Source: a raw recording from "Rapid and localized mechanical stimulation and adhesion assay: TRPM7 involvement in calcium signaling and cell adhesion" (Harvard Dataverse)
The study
The authors vibrate the gel beside human umbilical vein endothelial cells (HUVECs) with a glass probe and record intracellular calcium. One series varies gel coating; the other compares siRNA against the ion channel TRPM7 with non-targeting siRNA.

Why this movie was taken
It is one of many recordings collected to compare conditions; this one is a non-targeting siRNA control (given 2 days earlier), on a fibronectin-coated 20 kPa polyacrylamide gel at 37 C. Left: DIC. Right: same field, YPet/ECFP ratio of the Cameleon FRET sensor (higher = more calcium), log colour scale: blue <=1.5, cyan 2.0, green 2.7, yellow 3.7, red >=5. Brightness follows sensor fluorescence; colour in dim areas is unreliable. 40x widefield; pixel size about 0.4 µm (inferred). 18 unevenly spaced frames at 0, 30, 60, 90, 120, 150, 224, 229, 234, 239, 247, 253, 283, 313, 343, 373, 403 and 433 s. The stimulus (about 207 Hz, probe set about 6 µm from the cell edge, then lifted) fell in the unfilmed gap between frames 6 and 7; its exact time and the probe position are not logged. Fluorescence was smoothed and background-subtracted, with no bleach or drift correction.

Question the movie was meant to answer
Does the calcium ratio change after the vibration, and if so where, how much and for how long?

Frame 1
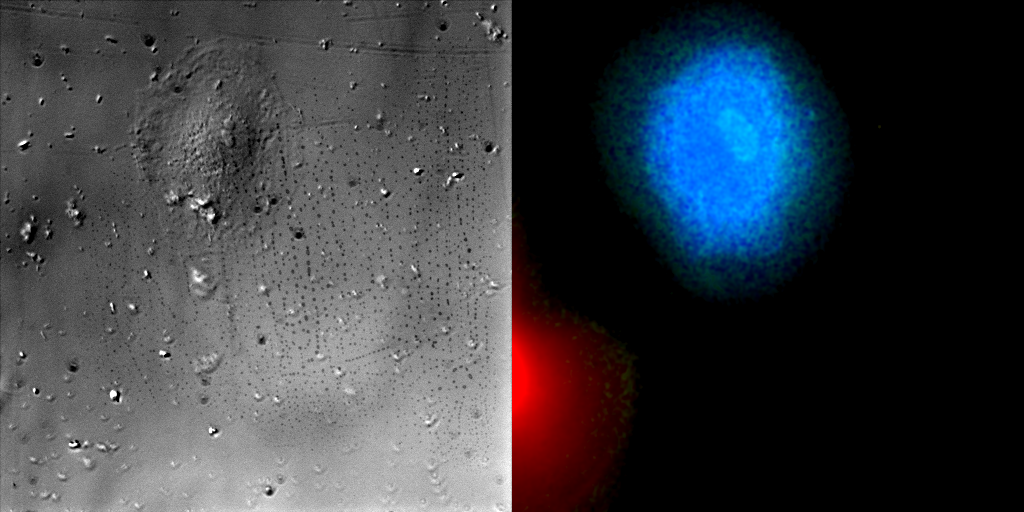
The system is a single HUVEC, an endothelial cell that lines vessels and senses force, attached through integrins to fibronectin on a soft gel. Vibration of the gel should reach its adhesions and actomyosin cytoskeleton and could open mechanosensitive channels such as TRPM7, which HUVECs express (PMC3606311) and this control siRNA should leave in place. In endothelial cells generally, pumps keep cytosolic calcium near 100 nM against millimolar levels outside and a loaded ER, so brief channel opening or store release can raise it quickly. Cameleon reports this when calcium-bound calmodulin folds onto its peptide partner and raises FRET from ECFP to YPet. The experiment asks whether the vibration triggers such a rise, and where and for how long.

Now the cell is at rest: the ratio is low and even, about 1.75 across its body, with no local hotspot. It is well spread, with a granular, organelle-rich centre and a thin margin. The dim fluorescent rim extends past the cell edge seen in DIC, so much of it is probably out-of-focus light, and its ratio is unreliable. A slightly higher oval, about 1.82, coincides with the probable nucleus, perhaps reflecting sensor environment or thickness rather than calcium. The saturated patch away from the cell is cut off by the edge of the field and has no clear cell beneath it in DIC, so it is probably autofluorescent material or light from something outside the field, and not evidence of a calcium-loaded neighbour.

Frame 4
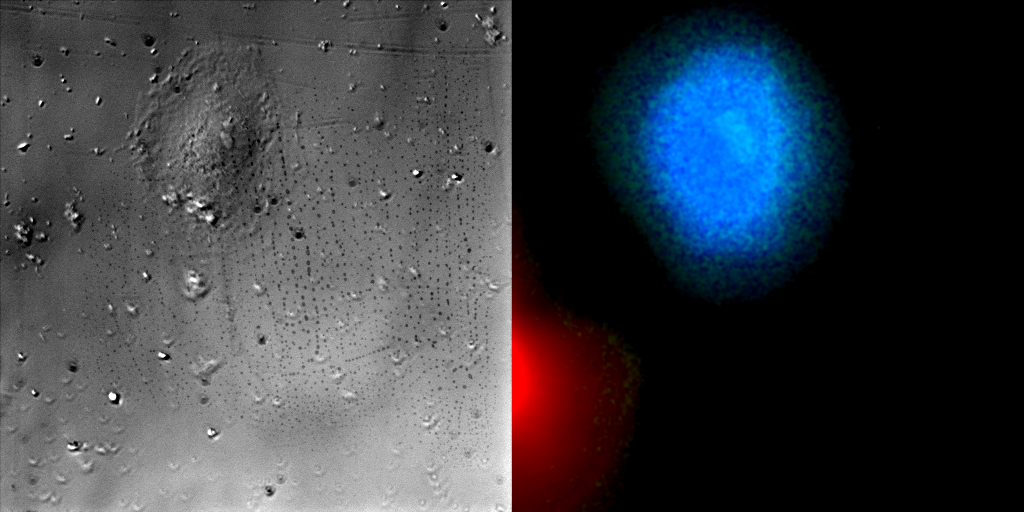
The cell holds its resting calcium steady. The ratio stays low across the body through all four samples, which span about 90 s by the listed acquisition times (the 76 s label assumes even spacing). No hotspot or wave appears, and the cell neither retracts nor visibly spreads. This stretch is pre-stimulus baseline, so leak into the cytosol is probably being matched by pumps returning calcium to the ER and out of the cell. Some endothelial cells oscillate spontaneously, but this one shows no sign of it, although a transient shorter than the 30 s sampling gap could be missed.

The slightly higher oval over the probable nucleus persists. Because calcium generally equilibrates through nuclear pores, a lasting offset fits sensor environment or thickness better than a calcium signal. The saturated patch is also unchanged, which supports reading it as something other than a signalling neighbour.

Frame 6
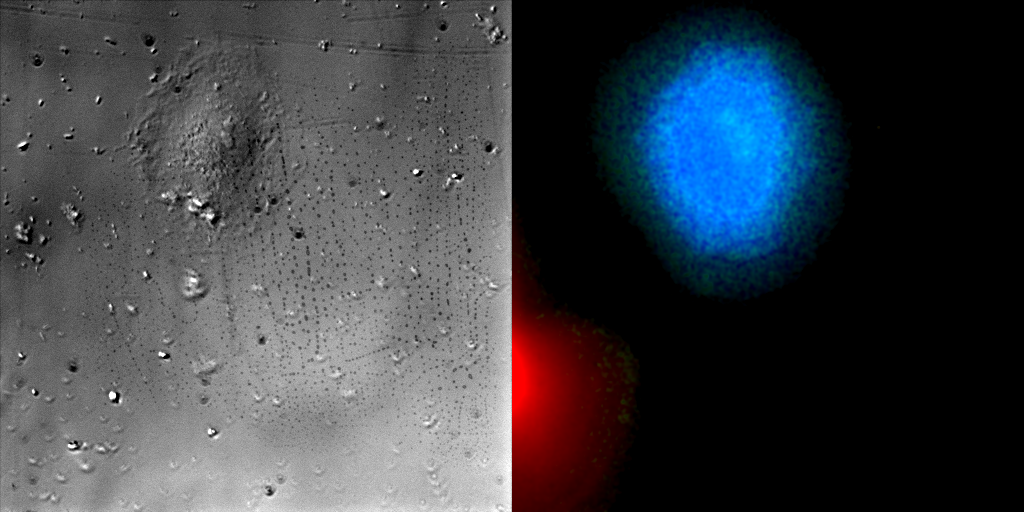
The cell is still at rest and did not visibly change: the sensor ratio stays low, about 1.75 across the body in both new samples, with only pixel-level flicker, and the DIC outline and granular centre hold their shape. By the listed times this is the 150 s sample, the last before the vibration, so the cell has kept a stable baseline, varying by less than about 0.01, for two and a half minutes. Calcium entry and leak are probably still balanced by the pumps, and a later sustained rise would be hard to blame on drift or ongoing oscillation.

The next sample comes 74 s later, with the stimulus at an unknown point between. A brief calcium spike could therefore rise and be cleared unseen, and its starting site would be lost.

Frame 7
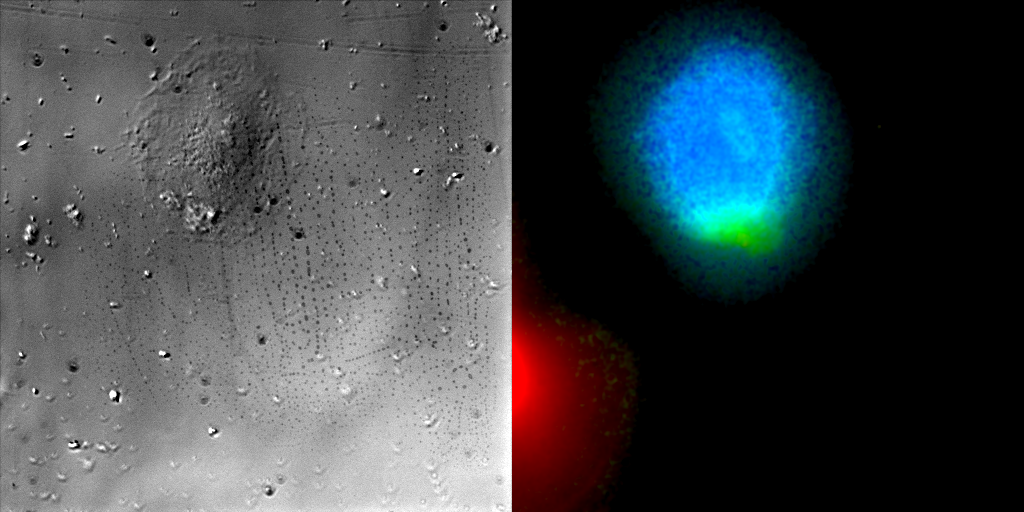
The cell now has a local calcium rise and a pulled-in margin, in the first sample after the vibration (224 s by the listed times). The sensor ratio reaches about 2.7 at the thin edge of the cell and falls to about 2 some 16 µm inside it; the middle of the body is only slightly raised (about 1.80 against 1.75) and the far side barely differs from baseline. Calcium is probably entering through mechanosensitive channels, or leaving nearby ER, and spreading inward while buffers and pumps limit its range. In mesenchymal stem cells, TRPM7 siRNA reduces force-driven entry (PMC4337650), but nothing here identifies the channel. An earlier, wider wave that has already receded would look similar.

The same edge has withdrawn by about 3 µm along a stretch of roughly 25 µm since the last sample, while the rest of the outline holds. Local actomyosin contraction, possibly calcium-driven, or direct displacement by the probe could do this. Loose clumps lying on the gel just outside this edge have been swept away, so it was probably the stimulated side. The granular clump on the cell has also been rearranged, but it lies about 15 µm from the centre of the rise, and total sensor brightness there has not increased, so displaced autofluorescent material is a poor explanation. Membrane damage letting calcium in remains possible.

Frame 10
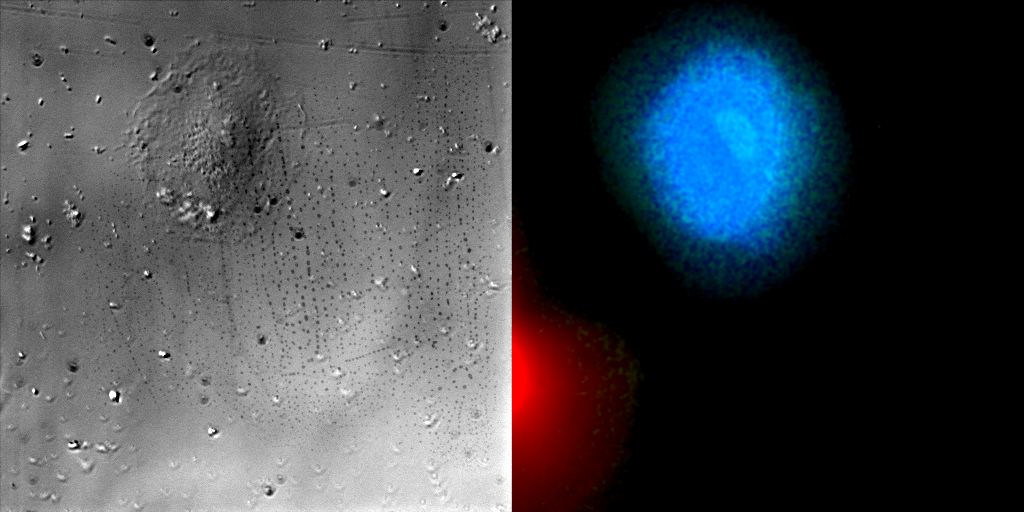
The cell clears its calcium rise from the edge inward. The sensor ratio at the edge drops from about 2.7 to 2.0 within 5 s, to about 1.8 after 10 s, and is back at its resting 1.75 by this sample (239 s by the listed times). As the edge falls, the cytoplasm 30-55 µm away and the probable nucleus reach their small maximum at 229 s, about 0.04-0.06 above baseline, and a trace of that remains at 239 s. This delayed, weakening spread fits diffusion of the excess into the larger cell body, with the nucleus following the cytosol, better than a regenerative wave of ER release, which should not fade so steeply with distance. Calcium influx or release has probably stopped, while plasma-membrane and ER pumps and buffers remove what is left.

The withdrawn margin does not return with the calcium; it creeps inward by up to about a micrometre more. The granular clump on this side remains, though loosened, while the signal vanishes, which favours calcium over autofluorescent debris. The fast recovery argues against a lasting membrane tear, but laser-wounded HUVECs reseal within 30 s (PMC10161044), so a small, quickly resealed wound is still possible. The peak and onset were missed, so an earlier, wider response that ended last at this edge cannot be excluded.

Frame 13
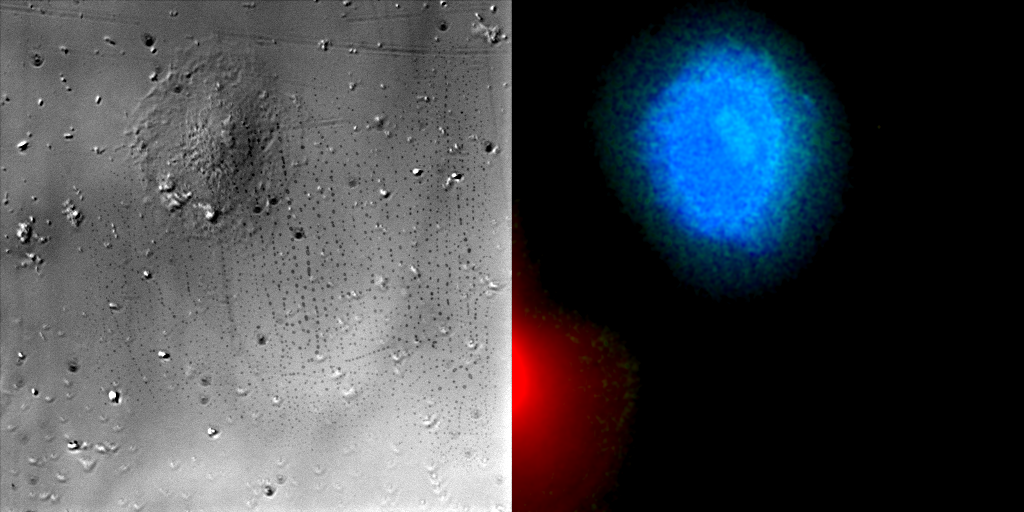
The cell returns fully to resting calcium, with no second rise in the three new samples (247, 253 and 283 s by the listed times). The edge that responded stays at its baseline ratio, about 1.75, and the faint excess left in the body and nucleus is gone by about 253 s. The response therefore looks like one local transient. Influx or release has probably ended, with the pumps again balancing leak and no oscillation set off, although the last 30 s gap could hide a brief spike.

The change in shape outlasts the calcium: the responding margin stays 3-4 µm inside its old position, with the rest of the outline little changed. Contraction that has not yet relaxed, or adhesions lost during the stimulus, could hold it there. The granular clump at that edge keeps loosening and, by 283 s, has separated into two groups, one drawn away toward the cell while the other stays anchored; clumps away from the cell change little. The cell may be moving attached material as its cortex shifts, or the clump may simply be coming apart. Because calcium stays low meanwhile, neither the withdrawn edge nor this movement is associated with a detectable signal, and a lasting membrane leak is less likely.

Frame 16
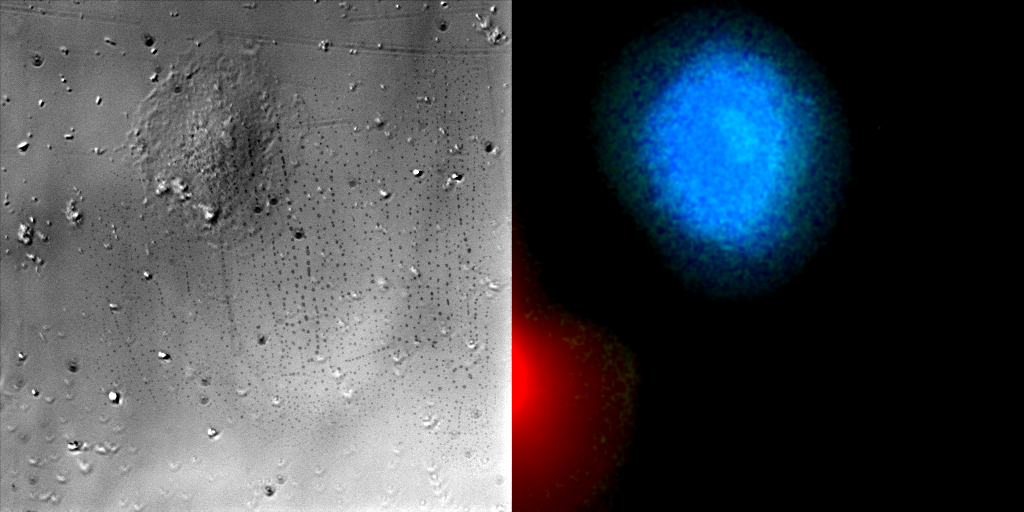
The cell keeps its calcium at the resting level, with no second transient in the three new samples (313, 343 and 373 s by the listed times). The sensor ratio stays near 1.75 across the body, including the edge that responded, and varies only by pixel-level flicker. The cell has now been quiet for about two minutes, so sustained store-operated entry or a delayed oscillation is unlikely, although brief spikes between the 30 s samples could be missed.

Part of the withdrawn margin starts to extend again: its middle moves out by a micrometre or more, and from 343 s a small curved ruffle appears just in front of it, while the neighbouring stretch stays pulled in. New actin-driven protrusion is therefore probably beginning where the cell had retracted, without a detectable calcium rise. Behind it, the separated clumps keep shifting: one group compacts and is drawn a few micrometres toward the cell centre, while its partner stays almost in place and clumps away from the cell hardly move. This selective motion favours material attached to the cell, perhaps carried by rearward flow of cortical actin, or folds of the cell surface itself, over simple crumbling, but debris settling remains possible.

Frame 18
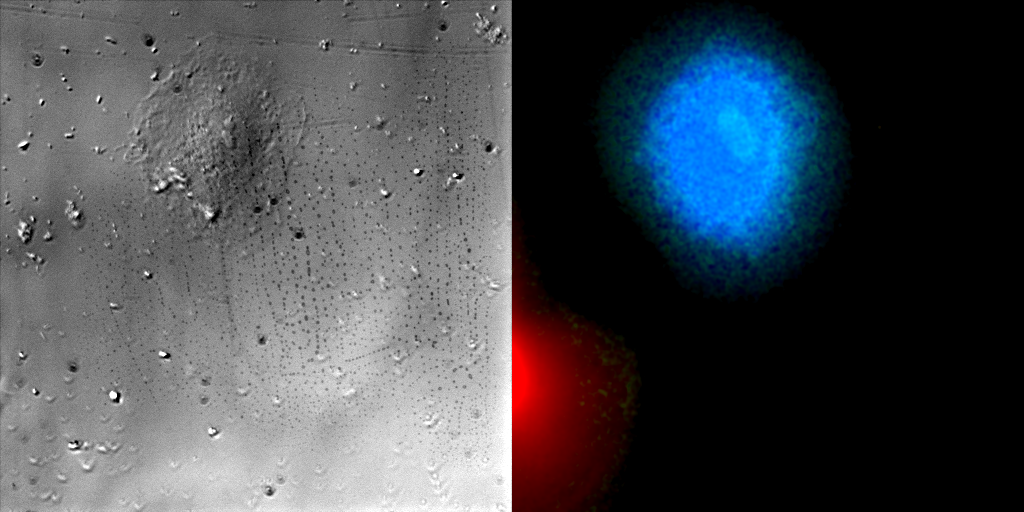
The cell ends the recording with its calcium at rest: the sensor ratio stays near 1.75 across the body in the last two samples (403 and 433 s by the listed times), and the responding edge does not light up again. The oval over the probable nucleus stands about 0.07 above the cytoplasm, the same offset as before the stimulus, so there is no sign of a late nuclear rise. The responding margin has recovered only part of the roughly 3-4 µm it lost, and the clump groups there continue to reshape slightly. On another flank a thin ruffle stands out along the margin; a similar one was present at the start and has come and gone since, so it probably reflects ordinary lamellipodial activity and not a response to the stimulus.

Overall, this control cell shows one local rise after the vibration, to about 2.7 at one edge, spreading weakly inward, back to baseline at the edge by 239 s and throughout the body by about 253 s, followed by three minutes of quiet. Pumps evidently restored the baseline, while the withdrawal of the same edge lasted much longer. Because onset and peak were unfilmed, the visible decline gives only a minimum duration, and one cell cannot show that TRPM7 carried the calcium.

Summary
A single HUVEC, spread on fibronectin over a soft gel, holds cytosolic calcium low because pumps match leak; vibration could reach its adhesions, cortex and mechanosensitive channels. By the listed times, the cell kept a stable low Cameleon ratio (about 1.75) from 0 to 150 s. At 224 s, the first sample after the vibration, calcium was raised at one edge, to a ratio of about 2.7, grading to about 2 some 16 µm inward, with only a slight rise further in. The edge fell to about 2.0 by 229 s, about 1.8 by 234 s and baseline by 239 s. Meanwhile cytoplasm 30-55 µm away and the nucleus rose by only 0.04-0.06, peaking about 5 s after the first sample and clearing by about 253 s, as expected for diffusion and not for a regenerative wave. Entry or release had probably stopped, with pumps, buffers and diffusion removing the excess. The same edge also withdrew by about 3 µm during the unfilmed gap, crept slightly further in, and re-extended only in part from about 343 s with a small ruffle. The cell stayed at resting calcium to 433 s, while granular clumps at that edge loosened and separated.

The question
Partly answered. Calcium is higher after the vibration than before, mainly at one cell edge, reaching at least about 2.7, back to baseline there by 239 s and in the whole body by about 253 s. The 0–150 s samples show the baseline, 224–247 s the rise, inward spread and decay, and 253–433 s the quiet. Onset, true peak, total duration and any earlier whole-cell response fell in the 74 s gap, so 2.7 is a lower bound on the peak. The unlogged stimulus time prevents measuring latency. The probe position is also unlogged, but loose clumps were swept from the gel beside this edge, and four other cells recorded the same day responded mainly on the same side of the field, so this was probably the stimulated side. Cause and channel are not established: there is no unstimulated comparison, and two same-day cells given TRPM7 siRNA still showed local edge rises (about 0.6 in ratio, against about 1.0 here), with knockdown not shown in the movies. Brief membrane wounding remains possible; moved debris is a poor explanation for the signal.

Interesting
1. Calcium stayed steeply graded from one edge as it decayed and reached the body and nucleus late and weakly. This fits local entry with diffusion and no regenerative ER release, although it could be the remnant of a wider response. Confidence is high for the gradient, moderate for diffusion, low for the source. Continuous imaging through the stimulus, with calcium-free medium or ER depletion, would test it.

2. The responding edge withdrew by about 3 µm over a stretch of some 25 µm while the rest of the outline held, and stayed in long after calcium had recovered. Calcium-driven actomyosin contraction, loss of adhesions or a direct push by the probe could each explain it; a smaller inward shift on the same side occurred in one TRPM7-silenced cell. Confidence is moderate to high for the withdrawal, low for its cause. Filming the probe with labelled adhesions, with and without myosin inhibition or calcium chelation, would test it.

3. Clumps at the responding edge separated, and one group moved inward, while most distant clumps hardly moved. They may be attached to the cell and carried by cortical actin flow, or may be settling. Confidence is low to moderate. Fibronectin-coated beads with labelled actin and myosin inhibition would test it.

4. Loose clumps outside the responding edge vanished between 150 and 224 s, which raises the possibility of direct probe contact or wounding. The quick recovery argues against a lasting tear, but laser-wounded HUVECs reseal within 30 s (PMC10161044). Confidence is low. A membrane-impermeant dye in the bath would separate wounding from channel opening.

